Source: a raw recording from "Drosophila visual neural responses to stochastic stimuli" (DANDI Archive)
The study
The authors change ion channel expression in single cell types of the fly's motion-detection circuit, image neurons in the optic lobe by two-photon microscopy while flies view visual stimuli, and ask how the timing of excitatory and inhibitory inputs bears on the speed tuning of motion detection. Tm3 is one of the excitatory medulla inputs to the direction-selective T4 cells, which respond to moving light edges.

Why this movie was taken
It is one of many recordings, made to compare Tm3 responses between control flies and flies with altered channels; it was not chosen for what it shows. This living female expresses the bacterial sodium channel NaChBac in Tm3, and GCaMP6f (brighter when calcium rises; 930 nm excitation) reports Tm3 activity. One fluorescence panel, 0 to 59.69 s, 195 frames, each an average of 4 raw frames (stated 13 Hz, so about 0.31 s apart; the rate is uncertain because a series header says 3 Hz). It is an excerpt (raw frames 4345-5124 of 11577), smoothed by 1 px, with fixed contrast. Frames appear already motion-corrected, which can leave black margins and jumps; bleaching is uncorrected. Stripes or uniform flicker are probably stray stimulus light. What was shown and when, the scale and the orientation are not recorded.

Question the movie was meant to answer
Does the calcium signal of Tm3 neurons expressing NaChBac change over time during a visual-stimulus session, and if so where and how fast?

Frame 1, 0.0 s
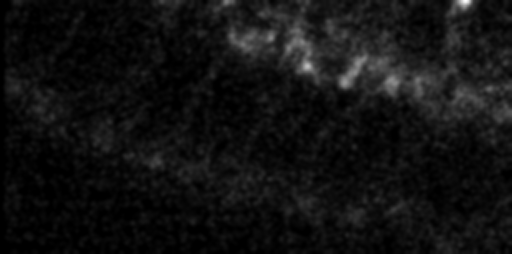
Tm3 neurons carry light-increment (ON) signals through the fly's medulla as a dense population tiling the retinotopic map. In other work, Tm3 takes input from the lamina neuron L1, spreads wide collaterals over several columns in layers M1 and M5, and synapses in M10 onto T4 dendrites, probably releasing acetylcholine (PMC5435463). T4 compares inputs of different position and timing to extract motion direction. These Tm3 cells also carry NaChBac, a voltage-gated sodium channel that inactivates 10–100 times more slowly than eukaryotic ones and often prolongs depolarisation, although in Kenyon cells it lowered excitability (PMC12487611). The experiment asks how such changes in input timing affect speed tuning.

At this moment calcium is unevenly distributed among Tm3 processes. One band of neurites holds discrete bright knots and a short rod-like process, while a second, roughly parallel band is much dimmer. The two bands are probably different arbor layers of the same cell population, with the dark gap crossed by thin axons too faint to resolve well; which layers they are cannot be told. Without a scale, and because Tm3 arbors cannot be assigned to single columns (PMC5435463), one knot should not be equated with one column. GCaMP6f brightness also depends on expression and focal depth, so this single frame cannot separate resting signal from a visual response. It serves as the baseline.

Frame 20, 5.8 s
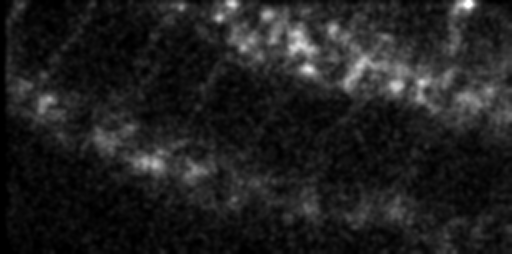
Calcium rises in Tm3 arbors of both layers, most simply because many cells across the map are depolarising together and opening voltage-gated calcium channels. The signal is flat until 2.2 s. The dimmer layer's clusters at one end begin first, at 2.5–2.8 s, and both bands are brighter by 3.1 s, hold roughly level to 4.9 s, then step up again by 5.8 s. The end clusters and their neighbours gain most, to two or three times their starting brightness, whereas the brighter layer rises by about two thirds. The tissue outside both layers hardly changes, which argues against stray stimulus light.

Thin processes now show crossing the gap, so the axons I called too faint to resolve can be partly seen. They support the bands being two layers of the same cells. Those leading to the end clusters brighten over the same seconds, as expected if calcium rises along whole neurons, though a slight focal shift cannot be excluded. NaChBac could enlarge or prolong the rise, but without a stimulus record that is a guess. The rod and main knots persist, so the plane is largely kept.

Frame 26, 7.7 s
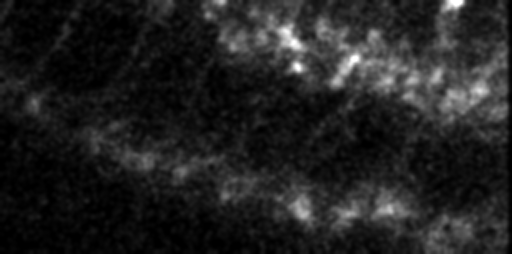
Calcium leaves Tm3 arbors at one end of the map while it rises in those of the middle and opposite end, so the population is not simply rising and falling as one. The brighter layer dims stepwise to a low near 6.8 s, partly recovers at 7.1 s, and by 7.7 s its rod and neighbouring knots brighten sharply. In the dimmer layer, the clusters at the end that led earlier stay raised until 7.1 s, about five seconds after their onset, and have lost most of their gain by 7.7 s. The opposite end starts up at 7.1 s and more than doubles by 7.7 s, with the middle following slightly later.

A stimulus moving or changing across the retinotopic map could recruit cells in this order, with calcium clearing where drive has stopped; without the stimulus record this is a guess. It weakens my earlier idea of a map-wide shared depolarisation. The sideways jump at 7.7 s comes mostly from the stored frame alignment, and the exchange remains when the same arbors are followed across it. NaChBac's contribution cannot be isolated.

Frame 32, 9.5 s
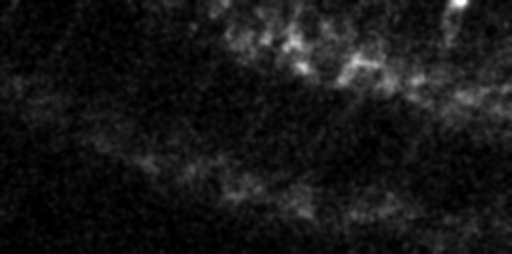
Calcium declines in Tm3 arbors of both layers, most simply because excitatory drive has eased, calcium channels have closed and pumps are clearing the ion. The fall is not smooth: the arbors dim at 8.0 s, recover at 8.3 s when the middle of the dimmer layer peaks, drop mainly by 8.9 s and then stay low. From that second peak the signal halves in about 0.6 s, which includes GCaMP6f's own decay, so it sets no clear limit on how long NaChBac prolongs depolarisation.

The end clusters are already near their resting level at 8.0–8.3 s, and the axons leading to them fade too. They therefore switch off while the rest of the map is still active, which strengthens the idea that different parts of the map are driven at different times. Clusters toward the opposite end lose most, while those in the middle keep a weak signal at 9.5 s, so the middle is last to peak and last to clear.

The rod's side branch changes clarity between single frames, but these are noisy, so this is not firm evidence of a moving focal plane. The 7.7 s brightening remains when the arbors are followed across the sideways jump, so it was not merely motion.

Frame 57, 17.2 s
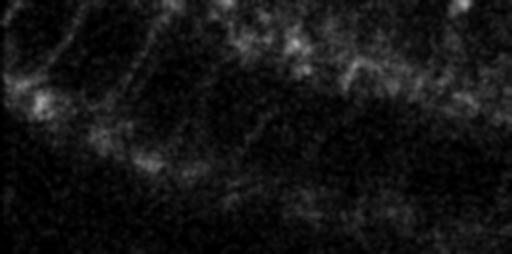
Tm3 arbors at one end of the dimmer layer raise their calcium again and hold it for about five seconds, while the middle and opposite end gain far less. The whole layer is faint through 12.0 s. The end clusters begin at 12.6 s, reach about three times their resting brightness by 13.5 s, apparently the same ones that led at 5.8 s, and stay two to three times above rest to 17.2 s. Their neighbours roughly double. That outlasts GCaMP6f's known decay, so calcium needs continued entry, through ongoing or repeated visual drive or lasting depolarisation. NaChBac could contribute, but the plateaus it gives other neurons are described as longer than 100 ms (PMC12487611), so a single opening would probably not suffice.

Axons leading from these clusters, and a knot where one reaches the brighter layer, brighten over the same period, as they should if calcium rises throughout those cells. The brighter layer instead flickers: brief rises at 14.5 and 16.3 s alternate with dips at 13.2, 15.1 and 16.9 s that reach slightly below its resting level. Changing light could both excite and inhibit these cells, but this is a guess, and a small focus change cannot be excluded. The onset follows the first rise by about 10 s.

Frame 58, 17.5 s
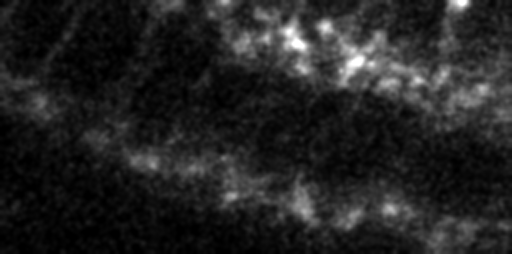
Tm3 arbors undergo an abrupt calcium rise in the middle and opposite end of the map, as if strong excitatory drive had opened calcium channels within one 0.3 s frame. The brighter layer's knots nearly double. The rod more than doubles, and side branches that were faint beside it light up, most simply because calcium fills neighbouring processes in the same plane. In the dimmer layer, clusters in the middle and toward the opposite end triple from close to their resting level.

The end clusters lose about a third of their signal in the same step, after almost five seconds of raised calcium. The exchange resembles the one at 7.7 s, about 10 s earlier, with drive apparently leaving one end of the map as it reaches the rest. The sideways displacement is smaller this time, yet the calcium change is at least as large, so movement is unlikely to be its main cause; a small focus change could still alter its size.

Repetition of the same order favours a paced visual stimulus, which remains a guess. Such a step is fast for GCaMP6f, but the frame interval is too coarse to show how NaChBac shapes it.

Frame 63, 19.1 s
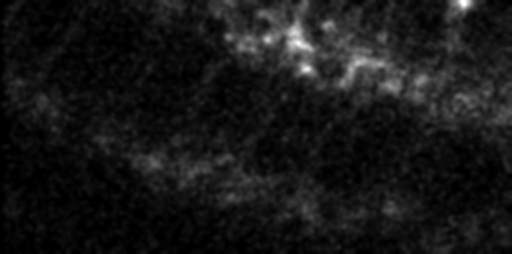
Tm3 cells complete a brief, widespread calcium rise and recover. From 17.5 to 17.8 s, knots, rod and the dimmer layer's middle and opposite-end clusters brighten further while keeping their outlines, and the tissue outside both layers stays dark. At 17.8 s the brighter layer is about two and a half times its resting brightness and the dimmer layer's active clusters four to five times. All then fade, halving in roughly one second, and the dimmer layer is not far above rest by 19.1 s. A shared ON input opening calcium channels, followed by pumping, would fit, but no stimulus record confirms it. The fall may reflect drive ending gradually as well as GCaMP6f's own decay, so it does not reveal a NaChBac effect.

The end clusters take no part. They keep fading to their resting level, as do their axons. By contrast, axons leading from the active middle of the map are clearest at about 18.2–18.5 s, when the arbors are already dimming. Calcium may rise and clear more slowly in the axons, which would fit their having fewer calcium channels, but that is a guess and a small focus change could add to it.

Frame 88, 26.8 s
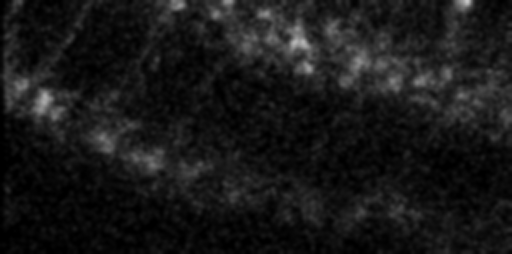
Tm3 arbors stay quiet for about three seconds, then those at one end of the dimmer layer raise their calcium and hold it. The layer remains near background through 22.2 s, so recovery after the last transient shows no sign of prolonged NaChBac-driven entry. The end clusters start up at 22.5 s, are clearly brighter by 23.1–24.3 s and reach almost three times rest by 26.8 s; their neighbours roughly double. Axons leading from them brighten over the same seconds, which fits renewed excitatory drive raising calcium along whole cells. The onset comes 10 s after the one at 12.6 s and 20 s after the first, so a repeating stimulus is the simplest pacemaker, although none is recorded.

The brighter layer strengthens slightly by 24.3 s, then drops within two frames to about 15% below its resting level at 24.9 s, stays low at 25.2–25.5 s and partly recovers. The rod dims with it and looks patchy. A fall below rest while the end clusters stay bright could mean that cells elsewhere in the map are briefly inhibited, or that this layer defocuses slightly; one plane cannot decide.

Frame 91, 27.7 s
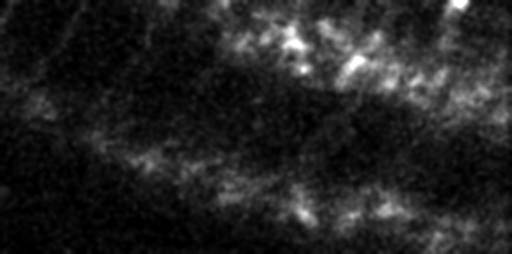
Tm3 arbors pass calcium activity from one end of the map to the rest for the third time. In the brighter layer, knots that largely keep their outlines gain almost half by 27.1 s, dip at 27.4 s and peak at 27.7 s, which fits fresh calcium entry. The rod thickens as it brightens and its side branches show, as they did at 17.5 s. In the dimmer layer, clusters toward the opposite end strengthen from 27.1 s and those in the middle mainly by 27.7 s, more than doubling overall. The end clusters are still bright at 27.1 s, begin to fade at 27.4 s and lose most in the last step, with their axons dimming more slowly.

The opposite end thus starts before the end clusters have switched off, so the two are briefly active together and a tilt that exchanges one for the other is not needed. Drive moving or changing across the retinotopic map would explain it better.

Similar exchanges came at 7.7 and 17.5 s, making three about 10 s apart. A repeating stimulus could drive this, but that is a guess, and NaChBac's part remains unknown.

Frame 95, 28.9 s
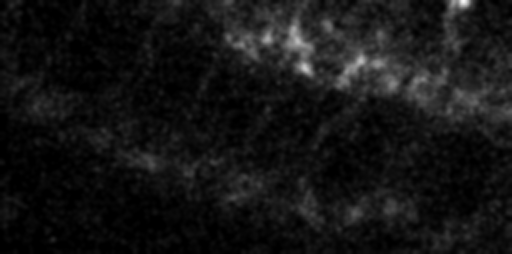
Tm3 arbors in both layers now lose calcium, as expected if excitatory drive has ended and pumps are clearing the ion. Knots in the brighter layer change little through 28.3 s and then dim by 28.9 s. In the dimmer layer, clusters toward the opposite end, brightest at 27.7 s, start to weaken by 28.0 s and lose most, while the middle holds until 28.3 s before falling. The end clusters are already near rest at 28.0 s and stay there. The rod keeps its position and slant as it fades, which again points to calcium loss. An axon from the middle of the map remains traceable at 28.9 s while the arbors dim, so axons may clear more slowly, though a slight focal change could contribute.

The fall takes about 1.2 s, close to those after 7.7 and 17.8 s. This strengthens the case for a recurring event roughly every 10 s, most simply visual drive. The early plateau could reflect continuing input or NaChBac-prolonged depolarisation; without the stimulus record, neither can be singled out.

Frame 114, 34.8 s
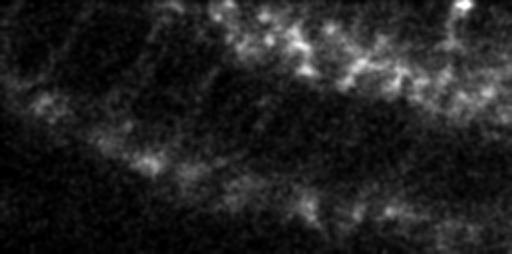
Tm3 arbors stay quiet for about three seconds, then calcium rises across both layers, starting at one end of the map. The dimmer layer is near background by 30.8–32.3 s, showing no prolonged NaChBac-driven entry after the last event. Its end clusters return at 32.6–32.9 s and strengthen to more than twice rest by 33.8 s, together with their neighbours and the axons that leave them. Between 33.8 and 34.8 s the middle and opposite-end clusters brighten too, along with most knots in the other layer, while the tissue outside both layers stays dark.

Both ends are now bright together, so a tilt trading one for the other cannot be the explanation; renewed excitatory drive opening calcium channels fits better. The map-wide step is smaller than the bursts at 17.8 and 27.7 s in the dimmer layer, and it arrives while the end clusters are still raised rather than as they switch off, so it is probably a separate response within the same active period.

The end clusters also began to brighten at 2.5, 12.6 and 22.5 s. A stimulus repeating every 10 s could pace this, and a control fly from the same dataset cycles at the same period, so NaChBac need not be its source.

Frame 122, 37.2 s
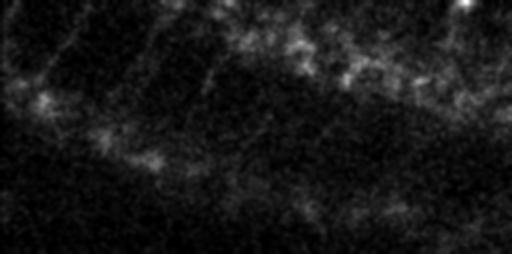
Tm3 arbors dip, undergo a second map-wide calcium rise as large as the last, and only then begin to recover. Both layers dim from 35.1 s to a low at 35.4 s. The end clusters and their neighbours rebound within one frame at 35.7 s, and by 36.0–36.6 s the brighter layer is back to about its 34.8 s level, with the middle and opposite-end clusters again more than double rest. The end clusters peak at 36.3 s at about three times rest, and axons near them are clear at the same time. Renewed excitatory drive opening calcium channels across the whole map fits this, because the image hardly shifts and both ends rise together.

From 36.6 s the signal falls quickly: by 37.2 s the brighter layer is near rest and the middle and opposite-end clusters are only slightly above it. The end clusters decline less and remain at twice rest, so drive probably persists there. The drop takes about 0.6 s, compatible with pumping and GCaMP6f's decay, and identifies no NaChBac-prolonged response.

Fluctuations this fast within the five seconds of raised end-cluster signal suggest a stimulus that itself varies from moment to moment, though that is a guess.

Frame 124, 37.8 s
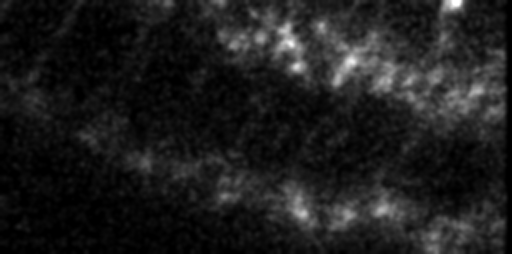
Tm3 arbors enter another calcium rise, and the exchange between ends of the map comes when a 10 s cycle would place it, after those near 7.7, 17.5 and 27.7 s. By 37.5 s the brighter layer's knots intensify. The dimmer layer's opposite end more than doubles in that frame, and its middle follows, reaching about twice its starting level by 37.8 s. Calcium channels opening under renewed excitatory drive could do this within one or two frames.

The end clusters, still at twice rest at 37.2 s, are almost back to rest by 37.8 s, and their axons fade with them. The rod keeps its place and thickens as in earlier exchanges. The large sideways jump at 37.8 s comes mostly from the stored frame alignment, which probably follows the changing brightness pattern; every region moves together, and the exchange remains once that shift is removed.

Four events so evenly spaced favour a repeating stimulus. With the opposite end again leading the middle, as at 7.7 and 27.7 s, recruitment of different parts of the retinotopic map in a fixed order is now the better explanation. NaChBac's role remains unresolved.

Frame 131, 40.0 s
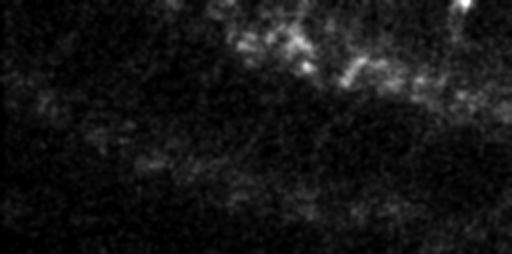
Tm3 arbors complete another calcium rise and then recover, as expected if excitatory drive ends and pumps clear the ion. In the brighter layer, knots and rod strengthen until 38.5 s. Axons beneath the rod sharpen in the same frame, so calcium may have risen along whole cells. The largest drop comes by 38.8 s, followed by slower fading to 40.0 s. The dimmer layer's opposite end is on a plateau from 37.8 to 38.5 s and its middle climbs to a peak at 38.5 s; both then fall, and by 40.0 s they are only slightly above rest.

The end clusters stay at their resting level throughout and do not brighten in exchange, so this decline is calcium loss rather than a tilt. Axons remain visible at 38.8 s as arbors dim, which suggests slower axonal clearance, although a little focus change could contribute.

Similar declines followed 17.8 and 27.7 s, supporting a cycle of about 10 s. The brighter layer retains more signal, perhaps from higher resting fluorescence. The roughly 1.5 s fall cannot by itself reveal a NaChBac effect.

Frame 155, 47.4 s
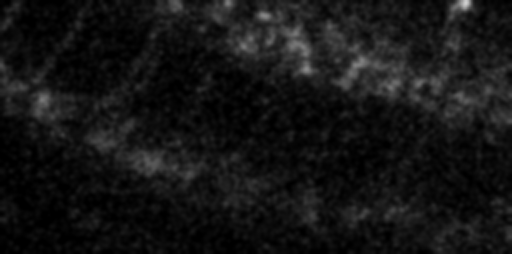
Tm3 arbors stay quiet until about 42.2 s, then calcium rises in both layers and later falls unevenly across the map. The end clusters start at 42.5–43.1 s. By 43.7 s knots and rod brighten while the rod keeps its slant, clusters along the whole dimmer layer strengthen together, and a stronger map-wide peak follows at 44.6 s. Renewed excitatory drive opening calcium channels fits this better than tilt exchanging one end for the other.

The layers then diverge. The middle and opposite-end clusters fade by 46.2 s while the end clusters keep rising, to about two and a half times rest at 46.8 s. The brighter layer drops abruptly by 46.5 s, reaches about 15% below its resting level at 47.1 s and regains most of that by 47.4 s. Ongoing local drive could hold the end clusters up, with axons beside them bright for the same reason, while cells elsewhere may be briefly inhibited; a small focus change in the brighter layer is the alternative.

End-cluster rises also began near 2.5, 12.6, 22.5 and 32.6 s, so each 10 s cycle has two phases, not only the exchange I emphasised. The quiet period again shows no lasting NaChBac-driven entry, though shorter effects cannot be judged here.

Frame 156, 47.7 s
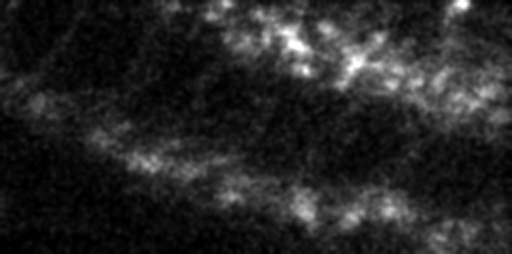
Tm3 arbors in both layers begin another calcium rise, as abrupt excitatory drive opens calcium channels within a single 0.3 s frame. In the brighter layer, knots double in brightness near their former positions and the rod more than doubles, its side branches filling in. In the dimmer layer, clusters in the middle and toward the opposite end, close to rest at 47.4 s, triple in place. GCaMP6f is fast enough to report such a step, but its onset is too coarsely sampled to show how NaChBac shapes it.

The end clusters barely change in this frame and are still clearly above rest, so the rest of the map switches on before they switch off. Both ends active at once is hard to explain by a tilt and suits drive that passes across the retinotopic map.

This is the fifth such event, after those near 7.7, 17.5, 27.7 and 37.5 s. Such regularity makes random focal wobble unlikely as the cause and favours a repeating stimulus, though none is recorded.

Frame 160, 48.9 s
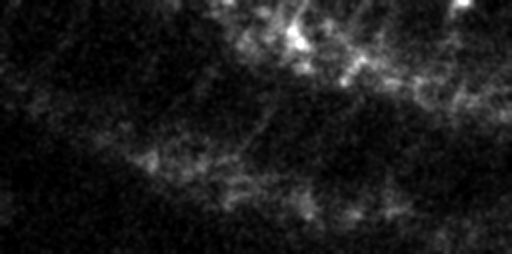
Tm3 arbors hold raised calcium for nearly a second, then lose much of it quickly, as if excitatory drive had lasted and then stopped. In the brighter layer, the largest knot and the rod's junction stay intense through 48.6 s, then most arbors dim by 48.9 s. The dimmer layer fades in sequence: its opposite end weakens by 48.6 s, the middle a frame later. The end clusters lose their remaining signal over the same second and are at rest by 48.6–48.9 s, so nothing brightens in exchange and calcium clearance fits better than a tilt. GCaMP6f is fast enough for much of such a drop.

Axons emerge across the gap from 48.0 s, and one reaching the middle of the dimmer layer remains traceable at 48.9 s. Axonal calcium that lags that of the arbors would explain this, though a slight focal shift remains possible.

Similar holds preceded the drops near 28.5 and 38.8 s, so my roughly 1.2 and 1.5 s falls lumped a plateau with a faster decline. Ongoing input or NaChBac could sustain the plateau; matched stimulus timing in control flies is needed to tell.

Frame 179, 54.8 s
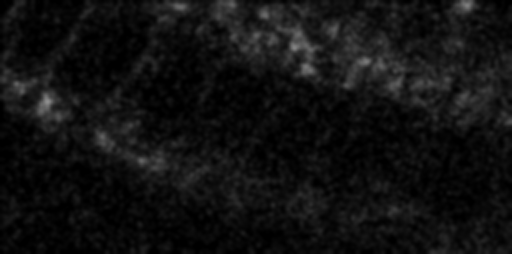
Tm3 arbors finish clearing calcium, stay quiet for two to three seconds, and then regain signal mainly at one end of the map. The dimmer layer is nearly at background by 49.8 s and remains weak through 51.7 s, again with no sign of lasting NaChBac-driven entry. Its end clusters return faintly by 52.3–52.9 s, reach about twice rest by 53.8 s and stay raised at 54.8 s, while the middle and opposite-end clusters remain quiet.

Renewed drive limited to that part of the map could open calcium channels there, and axons beside the end clusters brighten from 53.2 s, as expected if calcium rises throughout those cells. The brighter layer goes the other way after a brief rise at 53.5 s. By 54.8 s it has fallen about a fifth to a quarter below its quiet level, and the rod by over a third, while the end clusters hold. Suppression of resting calcium in cells elsewhere in the map would do this, as would a slight defocus of this layer alone.

The timing matches the earlier end-cluster phases, but no map-wide rise like that at 44.6 s has appeared so far, so that part of the cycle is less regular than the end-cluster brightening.

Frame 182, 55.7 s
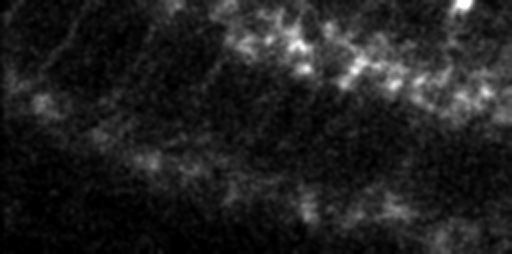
Tm3 arbors undergo a calcium rise in two stages. In the brighter layer signal climbs back from its dip to somewhat above rest by 55.1–55.4 s, then jumps steeply within the single frame ending at 55.7 s. Renewed excitatory drive opening calcium channels fits, because knots and rod intensify close to their former positions and the tissue outside the layers stays dark. In the dimmer layer, the middle and opposite-end clusters strengthen mainly in the same last step, the opposite end doubling.

The end clusters and the axons beside them stay at about twice rest throughout, so this is not an exchange between ends. It resembles the map-wide rises at 34.8 and 36.3 s, which also came while the end clusters were active, rather than the switches near 37.5 and 47.7 s.

It precedes the switch expected near 57.5 s and falls about two cycles after the 34.8 and 36.3 s rises. The map-wide phase that seemed missing at 54.8 s was therefore late rather than absent, as if the input within each active period varied from cycle to cycle. NaChBac could steepen the upstroke, but a control with the same stimulus is needed.

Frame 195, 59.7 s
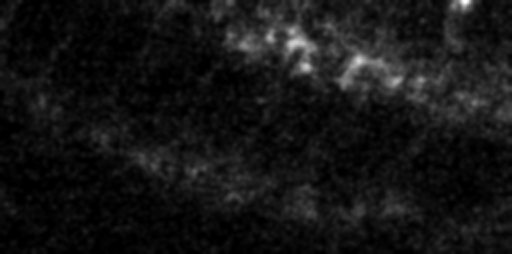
Tm3 arbors fluctuate, then undergo a stronger calcium rise on the 10 s schedule, and recover as excitatory drive presumably ends and pumps clear the ion. Both layers dim by 56.3 s and partly recover at 56.6–56.9 s, while the end clusters stay raised, so the drive is still varying within its active period. From 57.5 to 57.8 s the knots, the rod and the dimmer layer's middle and opposite-end clusters become intense, the dimmer layer's to more than four times rest, while the end clusters drop toward rest after about five seconds of raised calcium. The peak has no plateau: much is lost by 58.5 s, a small rebound follows at 59.1 s, and at 59.7 s the dimmer layer is only somewhat above background.

The sideways jump at the peak again comes mostly from the stored frame alignment. Axons crossing the gap stay traceable at 58.5–59.1 s as arbors dim, which fits slower axonal clearance, perhaps with a small focus change.

A sixth evenly spaced event supports paced visual drive. Repeated returns to near background argue against NaChBac locking Tm3 in lasting depolarisation; subtler effects on timing need controls shown the same stimulus.

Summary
Tm3 neurons carry light-increment signals through the medulla. In other work, their probably cholinergic synapses excite T4 dendrites (PMC5435463), which extract motion direction. Here Tm3 arbors occupy two roughly parallel layers joined by thin axons, and GCaMP6f reports calcium entering as the cells depolarise.

Calcium follows a 10 s cycle, seen six times. In the dimmer layer, clusters at one end start near 2.5, 12.6, 22.5, 32.6, 42.5–43 and 52.5 s and stay two to three times above rest for about five seconds, with briefer map-wide rises (34.8, 36.3, 44.6, 55.7 s). As they switch off, the middle and opposite end burst to three to five times rest, near 7.7, 17.5, 27.7, 37.5, 47.7 and 57.8 s, and the brighter layer about doubles. Arbors then clear and stay quiet for two to three seconds.

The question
Yes, the signal changes in both layers, most strongly in the dimmer one. Bursts rise in one or two frames (0.3–0.6 s) and, once past their peak, halve in about 0.3–1.2 s. The changes remain when the arbors are followed through the sideways jumps, which come mostly from the stored alignment. Each axon brightens with the clusters it leads to, so calcium is the best explanation, although small focus changes cannot be excluded. A control fly of this dataset also cycles at 10 s, raised about twofold for some 4.5 s, and a slowpoke fly at nearly the same period, so a repeating stimulus is the likeliest pacemaker and NaChBac is not needed for it. All durations would lengthen if the 3 Hz header were right. Without stimulus times and matched fields, the movie cannot show what NaChBac changes; repeated returns to rest argue against lasting depolarisation.

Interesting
First, the end clusters lead and the rest of the map bursts as they stop, often with the opposite end before the middle. Both can be bright at once (27.1, 47.7 s), so stimulus-driven recruitment across the retinotopic map fits better than tilt. I am confident of the order, less of the cause. Stimulus logs would decide.

Second, the brighter layer sometimes falls below its quiet level while the end clusters stay raised (24.9, 47.1, 54.8 s, by about 10–25%). This may be inhibition of resting calcium or slight defocus. My confidence in the cause is low; a calcium-insensitive red label would test it.

Third, axons of the bursting cells peak about one to three frames after their arbors in burst-aligned averages. Slower axonal calcium could explain this, but focus could contribute. Faster volumetric imaging would tell.

Fourth, flies differ: one other NaChBac fly shows sharp transients of about two seconds at uneven intervals, and another no clear cycle. This may be NaChBac variability, or merely different fields and stimuli. Brief flashes in control and NaChBac flies, with voltage recording, would separate these.

